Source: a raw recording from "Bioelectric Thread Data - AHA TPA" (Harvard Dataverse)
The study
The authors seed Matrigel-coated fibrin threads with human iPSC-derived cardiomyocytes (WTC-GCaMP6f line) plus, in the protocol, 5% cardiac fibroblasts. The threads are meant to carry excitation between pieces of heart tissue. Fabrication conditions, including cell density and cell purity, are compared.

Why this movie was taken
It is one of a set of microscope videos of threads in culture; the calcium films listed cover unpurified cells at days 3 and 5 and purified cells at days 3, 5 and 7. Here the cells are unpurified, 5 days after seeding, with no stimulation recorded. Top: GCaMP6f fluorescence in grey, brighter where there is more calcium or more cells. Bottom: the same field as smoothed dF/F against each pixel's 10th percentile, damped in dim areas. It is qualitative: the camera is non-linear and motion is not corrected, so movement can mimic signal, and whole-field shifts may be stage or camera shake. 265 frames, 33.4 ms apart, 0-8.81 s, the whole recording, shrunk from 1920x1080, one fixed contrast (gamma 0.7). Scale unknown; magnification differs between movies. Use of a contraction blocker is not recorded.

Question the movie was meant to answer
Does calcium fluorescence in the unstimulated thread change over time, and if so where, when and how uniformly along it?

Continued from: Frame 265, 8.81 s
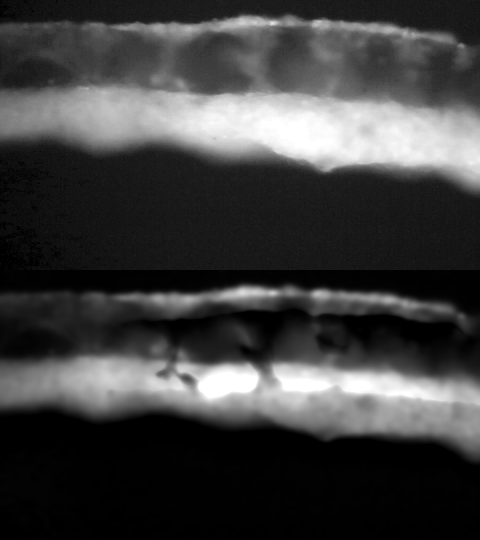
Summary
Cardiomyocytes in the thread's hazy band beat spontaneously, and each beat raises cytosolic calcium, reported by GCaMP6f, before the thread moves. Transients began near 0.57, 4.24 and 7.88 s, about 16 beats per minute. The first two rose for about 0.9 s, levelling off near 1.3-1.5 s and 5.1-5.2 s, and lasted about 2.5-2.7 s. The third was nearing its peak when recording ended at 8.81 s. The band brightened along its whole visible length without a resolved wavefront, so gap junctions probably spread excitation quickly from a pacemaker I could not locate. L-type entry, sarcoplasmic release, and removal by SERCA and the sodium-calcium exchanger would explain the rise and fall, but none was tested. Displacement toward the strip's outer side began less than 0.1 s after each calcium rise and outlasted much of its decay, as troponin-triggered crossbridges and elastic fibrin would predict. One end moved about a third less than the other, so the thread bent or pivoted. Sparse cells on the thread beyond the strip's non-tapered end probably fired with the band. The strip and clusters appeared to be carried passively; they brightened modestly with each beat, but not separably from movement and the surrounding glow.

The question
Partly answered. Calcium fluorescence does change in the unstimulated thread: the band is near rest at 0.00 and 7.51 s, rising at 4.67 s, roughly two-thirds relaxed at 2.37 s and near its third peak at 8.81 s. The rise at 4.24-4.30 s, while the thread barely moved, is the best evidence that this is calcium rather than displacement. Onset is uniform along the band to within about one frame, but amplitude cannot be compared reliably because of clipping, moving edges and the non-linear camera. The strip's changes mostly track position, so its activity stays unproven. Unknown scale, blur and 33 ms sampling prevent a conduction-speed measurement, and three onsets only suggest regularity.

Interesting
1. The band's transient fills about two-thirds of each cycle. Its slowness repeats, so I am fairly confident of it, but not of the cause: immature calcium handling, a long action potential or cool medium. The indicator is unlikely to set the 0.9 s rise, since it responds within tens of milliseconds in vitro, though its unbinding half-time of about 0.06 s at 37 °C and 0.3 s at 20 °C [PMC5138832] could lengthen the decay. A day 3 unpurified thread in the same collection peaks about 0.5 s after onset. Voltage imaging at controlled temperature, with caffeine to test stores and SERCA inhibition, would separate these.

2. The main cluster column and strip are bright at rest yet show no clear transient of their own. They may hold non-myocytes, uncoupled myocytes or calcium-overloaded dying cells, a possible consequence of not purifying. Confidence is low for both, because the column brightens about as much as the gaps beside it and movement could mask activity in the strip. Motion-corrected imaging with a contraction blocker, then troponin, vimentin, connexin-43 and viability staining, would test this.

3. Glow on the thread between strip and band rises with every beat and reaches the margin beyond the strip's non-tapered end (8.81 s). There it is brightest far from the band and weakest in an arched gap right beside it, with the same pattern each beat, so a sparse layer of active cells is much more likely than scattered band light. The smoother glow between the clusters could still be scatter. Confocal or light-sheet calcium imaging would show how far the layer extends.

